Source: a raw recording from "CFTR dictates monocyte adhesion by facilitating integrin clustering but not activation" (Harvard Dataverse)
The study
The authors ask how CFTR, the channel mutated in cystic fibrosis, bears on monocyte adhesion and integrins. In this assay monocytes are perfused through a chamber described in the paper as coated with P-selectin and ICAM-1, with or without the chemokine CCL2 and with 0, 10 or 50 µM CFTR inhibitor, on three experiment days.

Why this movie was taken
It is one field of many, recorded to compare conditions. Here there is 50 µM inhibitor (compound and timing not recorded) and no CCL2 (inferred from the folder label). 'Adherence' names the assay, not what each cell does. The cell source is not recorded; other folders use human blood monocytes. Single panel, transmitted light with DIC-like relief, no fluorescence; integrins are not labelled. Dark bands at top or bottom appear to be channel walls. Flow runs right to left (inferred). 30 raw frames, 0.1 s apart (inferred), 0 to 2.9 s; 512 x 512 px, about 0.97 µm per pixel (inferred). Fixed contrast, no registration. Shear stress and time since perfusion began are unknown, and cell density varies between fields.

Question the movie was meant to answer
How do monocytes treated with CFTR inhibitor, without CCL2, behave on the coated surface under flow?

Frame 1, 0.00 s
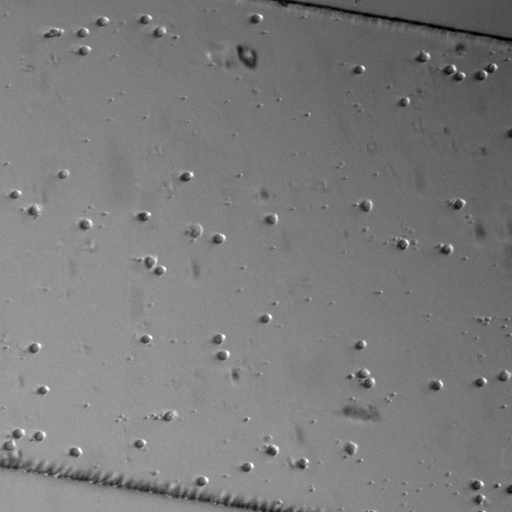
Monocytes leave blood by a sequence of steps this chamber reduces to its basics. In other work, PSGL-1 on the cell's microvilli forms fast-breaking bonds with P-selectin, so the cell tethers and rolls; chemokine signals such as CCL2 through CCR2 then switch integrins (LFA-1, Mac-1) to a high-affinity state that grips ICAM-1 and arrests the cell against shear. Here CCL2 is absent, so any firm hold must come from selectin bonds, basal integrin activity or another stimulus, and the CFTR inhibitor tests whether losing channel function changes that balance.

About fifty cells, roughly 10–12 µm across and so monocyte-sized, lie at or near the coated surface, mostly singly with a few touching pairs. Most are compact and round with a crisp outline, so they have not visibly flattened or polarised, as monocytes often do minutes after arrest. Several carry small particles, in some cases strung out on the presumed downstream side; these are probably platelets or membrane fragments, and their alignment fits drag by flow. Similar specks dot the surface between cells.

One frame cannot separate rolling from arrested cells; displacement over the next seconds will, although without an untreated field it cannot isolate the inhibitor's effect.

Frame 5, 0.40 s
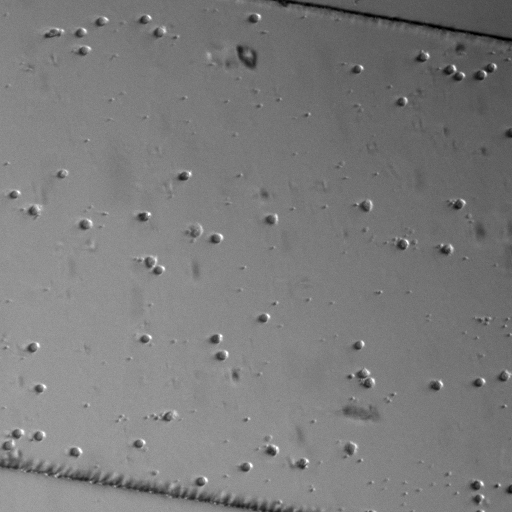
The field separates into monocytes that roll and monocytes that hold. Slightly more than half, about 30 of some 55 and mostly smooth, round, single cells, creep the same way by about 0.3–4 µm in 0.4 s (median 1 µm, or some 1–9 µm/s), while surface specks stay put, so this is cell movement rather than stage drift, and its direction supports the inferred flow. Cells freely carried near the wall would normally go much faster, so these are probably rolling: P-selectin bonds break upstream as new ones form downstream, without integrins locking the cell.

The remaining cells do not measurably move. Many of these are rough-edged or carry attached particles, including the strung-out ones. If the particles are platelets, their P-selectin could add bonds; equally, longer-held cells may simply have collected debris. Without CCL2, basal LFA-1 or Mac-1 activity may hold some, but 0.4 s cannot distinguish lasting arrest from a pause or very slow rolling.

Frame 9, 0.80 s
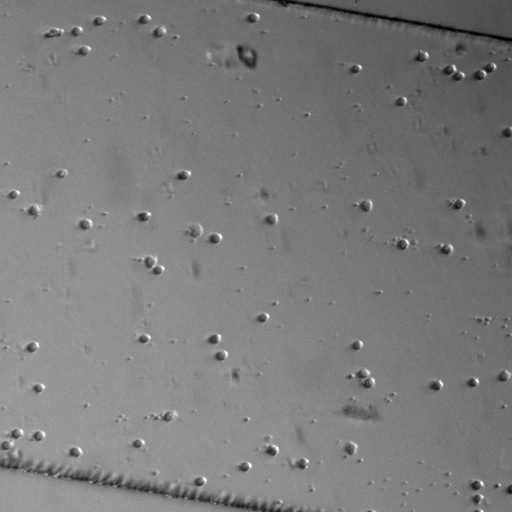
The rolling monocytes keep creeping downstream, and one now shows that this motion is uneven. A smooth, round cell at the upstream side of the field creeps at about 10 µm/s until 0.5 s, jumps nearly 4 µm in the next 0.1 s, then slows again, for a total of roughly 6 µm, while a rough-edged cell just downstream stays put. This lurch and recovery fits a load-bearing group of P-selectin–PSGL-1 bonds failing and the cell being caught again by new ones. A patchy coating or stretched membrane tethers could also contribute. Another roller, upstream of the flattened, irregular cell, covers about 4 µm; most others advance only about 0.5–2 µm.

Free flow also shows itself. At 0.6–0.7 s something, perhaps an untethered cell, crosses the field as a blurred streak in the rollers' direction at about 2.4 mm/s, hundreds of times faster than they move, so the rollers are held back by bonds rather than drifting. It passes over several without dislodging them. A fainter streak, barely above noise, runs within about 10 µm of the lurching cell as it jumps; a push from passing fluid is possible.

Cells carrying particle strings still do not move, which does not yet prove integrin-mediated arrest. The split is not strictly by appearance, since a rough-edged cell near the channel wall also creeps. No roller visibly converts to lasting arrest, and no held cell detaches.

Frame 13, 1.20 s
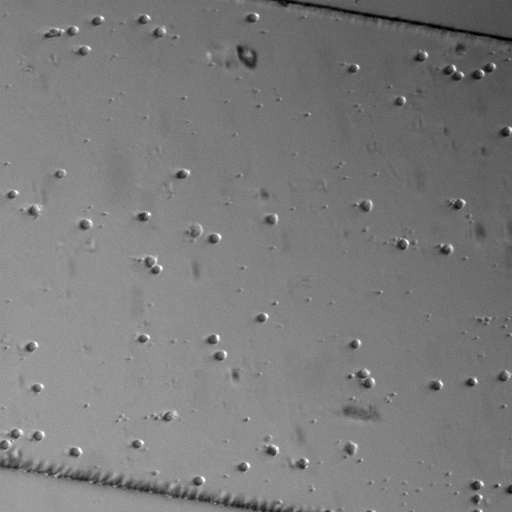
Monocytes keep rolling or holding as individuals, and contact with a neighbour does not decide which. In the touching pair in mid-channel, the smooth cell shifts about 1.5 µm downstream while its rough, particle-bearing partner stays put. Near the upstream channel wall, one smooth cell edges about 0.7 µm along its stationary neighbour, and in the next pair the leading cell advances nearly 2 µm while the trailing one gains only about 0.6 µm. Any cell-cell bonds are therefore too weak or compliant to stop this movement, leaving each cell's own bonds with the coating as the more likely control.

The fastest well-resolved roller covers about 4 µm, near 10 µm/s, as it approaches a flattened, irregular cell that does not move, then brakes abruptly by 1.2 s when their edges are only about 2 µm apart; most others advance 0.5–2 µm. Such uneven speeds fit random P-selectin bond turnover, though local coating density could differ too.

Most particle-bearing cells remain in place through 1.2 s, but so do several smooth, round ones, so attached particles are not required for holding. Basal integrin activity remains possible without CCL2. I see no clear switch from rolling to lasting arrest.

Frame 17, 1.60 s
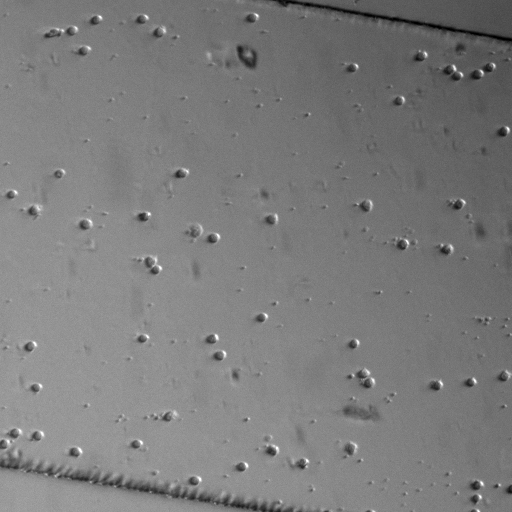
Rolling monocytes change speed individually, as expected when a few bonds carry each cell. A smooth cell beside the lower channel wall is now the fastest well-resolved roller, moving about 4 µm downstream, more than 2 µm of it between 1.4 and 1.5 s, then gaining little. A freely carried object, seen only as a faint streak, passes within about 10 µm of it in that same moment, so a brief disturbance of flow may have helped break its bonds; rollers equally close to the streak did not lurch. The roller nearing the flattened, irregular cell advances only about 0.7 µm, although it was among the fastest before. It may have formed more bonds, or its neighbour may be blocking it or altering local flow. The smooth partner in the mid-channel pair slows to about 0.7 µm but keeps creeping.

Most other rollers creep about 0.5–2 µm, roughly 1–4 µm/s. Dense P-selectin could sustain this alone; in neutrophils on P-selectin without chemokine, adding ICAM-1 prolongs tethers through LFA-1 and Mac-1 (PMC9692129), a possibility here that unlabelled cells cannot test.

Particle-bearing cells and several smooth ones stay put through 1.6 s without spreading. These slowdowns are too brief to call arrest, and I see no held cell detach.

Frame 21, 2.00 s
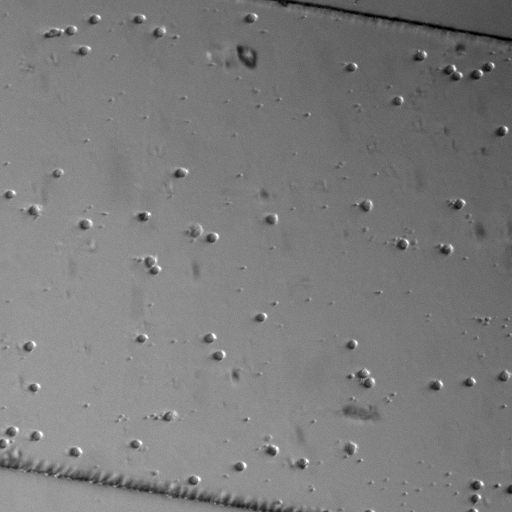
Rolling on short-lived bonds continues, and the fastest cell has changed again. A smooth monocyte in the downstream cluster beside the lower wall advances about 3–3.5 µm, mostly between 1.7 and 1.9 s, while the smooth cell just behind it gains only about 1 µm. Another roller near the opposite wall covers about 2.5 µm, and most others move 0.5–2 µm. Such differences between close neighbours are hard to explain by bulk flow alone and fit each cell's own changing set of P-selectin–PSGL-1 bonds, although patchy coating remains possible.

The roller behind the flattened, irregular cell still creeps about 0.7 µm, and only 1–2 µm now separate their visible edges. The cell bodies do not clearly touch, but microvilli or membrane tethers could span so small a gap, so obstruction by the neighbour, more bonds and disturbed flow all remain possible.

The string-bearing cells and several smooth ones have now held for 2 s without visible spreading. Their grip resists this flow without added CCL2, but whether basal integrins or many selectin bonds provide it is unresolved. I see no clear rolling-to-arrest switch or detachment.

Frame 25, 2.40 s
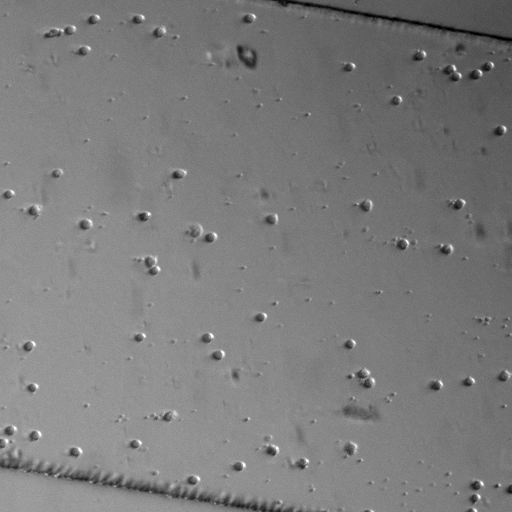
Rolling continues, but this interval holds no large lurch, as if bond loss and re-formation were better matched across the rollers. The fastest, including a smooth cell in the lower half of the channel, advance only about 2–2.5 µm, while that cell's close neighbour gains about 1 µm. One covers most of its distance between 2.1 and 2.3 s and another moves almost evenly. Together these suggest bonds failing singly or in small groups, although single bonds cannot be seen.

The smooth partner in the mid-channel pair creeps about 1 µm again beside its stationary, particle-bearing neighbour, consistent with slow, continuing rolling. A dark, elongated cell in mid-channel also shifts about 2 µm with a slight sideways component, probably rotating as it rolls. This again shows that irregular shape does not ensure holding.

The string-bearing cells stay put through 2.4 s without visible spreading. I see no new lasting arrest or detachment.

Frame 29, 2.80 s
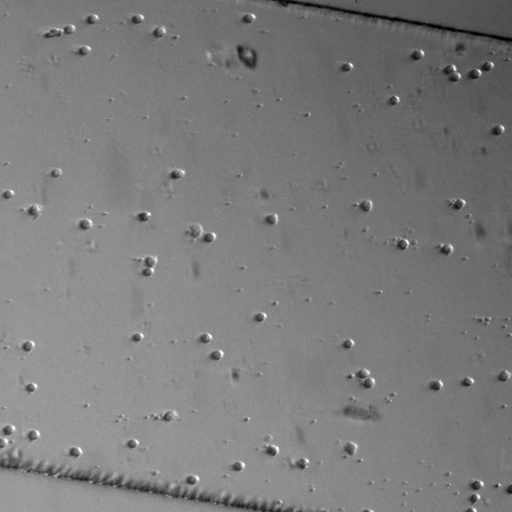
The smooth monocyte in the mid-channel pair breaks from its creep into the largest lurch since the one near 0.6 s. It gains about 1 µm by 2.6 s, then 5 µm by 2.8 s, near 25 µm/s. Several load-bearing P-selectin–PSGL-1 bonds probably failed close together. Just before, between 2.4 and 2.6 s, a freely carried object, perhaps an untethered cell, crosses the field at about 3 mm/s, some thousand times faster than the rollers, and passes within about 20 µm of this pair. Its disturbance of the flow could have triggered the slip, but two rollers it passed at similar or smaller distances did not lurch, so this may be coincidence. The lurching cell ends beside its stationary, particle-bearing partner, having passed from its upstream flank with a slight sideways shift and no visible gap. The partner may have deflected it sterically, or weak cell-cell bonds may have acted as a pivot; either way, the partner's own hold withstood the push. The movie has not shown whether new bonds have caught the cell.

Other rollers still advance about 0.5–2.5 µm, and the string-bearing cells stay put without spreading. Over 2.8 s, inhibitor-treated cells without CCL2 both roll and hold, with no clear conversion to lasting arrest. Attributing that balance to CFTR inhibition needs untreated fields and longer tracking.

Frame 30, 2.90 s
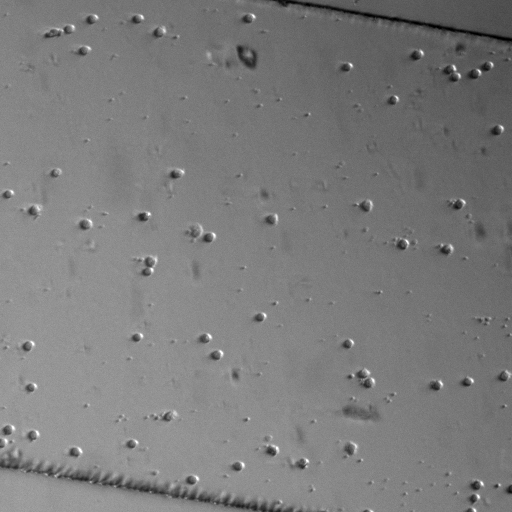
The smooth monocyte in the mid-channel pair has been braked. After its lurch it gains only about 0.5 µm in this last 0.1 s, so its speed falls from about 25 µm/s to about 5 µm/s. It remains close beside its stationary, particle-bearing partner. New P-selectin–PSGL-1 bonds have probably caught it, as expected if it rolls rather than detaches, although contact with the partner could also help slow it. One interval this short cannot show arrest.

A few other rollers, mostly smooth and round, advance about 0.5–1 µm, near the limit of measurement, while the string-bearing cells and several smooth ones do not move.

Over 2.9 s, monocytes in 50 µM inhibitor without CCL2 show stepwise rolling alongside sustained holding, with no clear conversion to lasting arrest and no spreading. Selectin bonds probably carry the rollers, but whether basal integrins secure the held cells, and whether CFTR inhibition changes either fraction, requires comparison fields, integrin blockade and longer tracking.

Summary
Rolling on P-selectin resists shear through PSGL-1 bonds that break behind the cell as others form ahead; in other work, chemokine-activated integrins then convert rolling to arrest on ICAM-1. Here the monocytes do both, but none visibly converts. Over 0.00–2.90 s, about 30 of roughly 55 cells creep 4–14 µm roughly parallel to the channel walls, averaging about 3 µm/s, while the rest move less than about 1 µm. Objects carried freely past them, perhaps untethered cells, streak by at 2–3 mm/s in mid-field (clearest at 0.6–0.7 and 2.4–2.6 s), confirming the flow direction and that adhesion slows the rollers about a thousandfold. Rolling is stepwise: an upstream cell lurches nearly 4 µm at 0.5–0.6 s, and the smooth cell of the mid-channel pair about 5 µm at 2.6–2.8 s, then slows by 2.9 s. Groups of bonds probably failed and new ones caught each cell. Most particle-bearing cells, and several smooth ones, hold without visible spreading. Selectin bonds probably carry the rollers; basal integrins, many selectin bonds or platelet P-selectin could secure the others.

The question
Monocytes in 50 µM inhibitor without CCL2 roll slowly or hold in place, in roughly similar numbers, as comparing 0.00 with 2.90 s shows; the intermediate frames show that the same cells keep rolling or holding. I see no detachment, spreading or clear rolling-to-arrest switch. The movie answers the question partly: it describes the behaviour well for 2.9 s, but cannot show whether holding lasts or when it began. It gives no evidence on whether CFTR inhibition caused any of it. Two untreated fields from the same day also contain both rollers (median about 2 µm/s, against about 3 here over the same 2.1 s) and holders, so neither behaviour is peculiar to inhibited cells, and so few fields cannot establish a difference. In one untreated field with CCL2, many more cells are present and nearly all hold. Deciding needs many matched fields with 0 and 10 µM inhibitor, with and without CCL2, known shear and timing, and integrin blockade.

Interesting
1. Particle-bearing cells mostly hold, whereas rollers are mostly smooth. Bound platelets may add P-selectin bonds or activate integrins, or long-held cells may collect debris. The association is fairly clear, its cause unknown. CD41 staining, platelet depletion and tracking from first capture would help.

2. In two touching pairs, a smooth cell slides around its stationary partner and stays close (mid-channel and near the upstream wall, 0.00–2.90 s). Weak cell-cell bonds, perhaps L-selectin–PSGL-1, could act as a pivot, or the partner may just deflect it. Confidence is low to moderate; L-selectin blockade and comparison with isolated rollers would test this.

3. The largest lurches (0.5–0.6, 1.4–1.5 and 2.6–2.8 s) each coincide with, or closely follow, a freely carried object passing within about 10–20 µm. Its flow disturbance or a touch might break bonds. Two of the three streaks are faint and most rollers passed this closely do not lurch, so confidence is low; faster imaging and more fields would test it.

4. A roller covers about 10 µm in the first 1.2 s, then abruptly slows to about 3 µm over the remaining 1.7 s, once within about 2 µm of the held, irregular cell, almost touching it by 2.90 s. Obstruction, flow shielding or extra bonds could explain this. With one clear example, confidence is low; measure many approaches, using inert beads as obstacles.

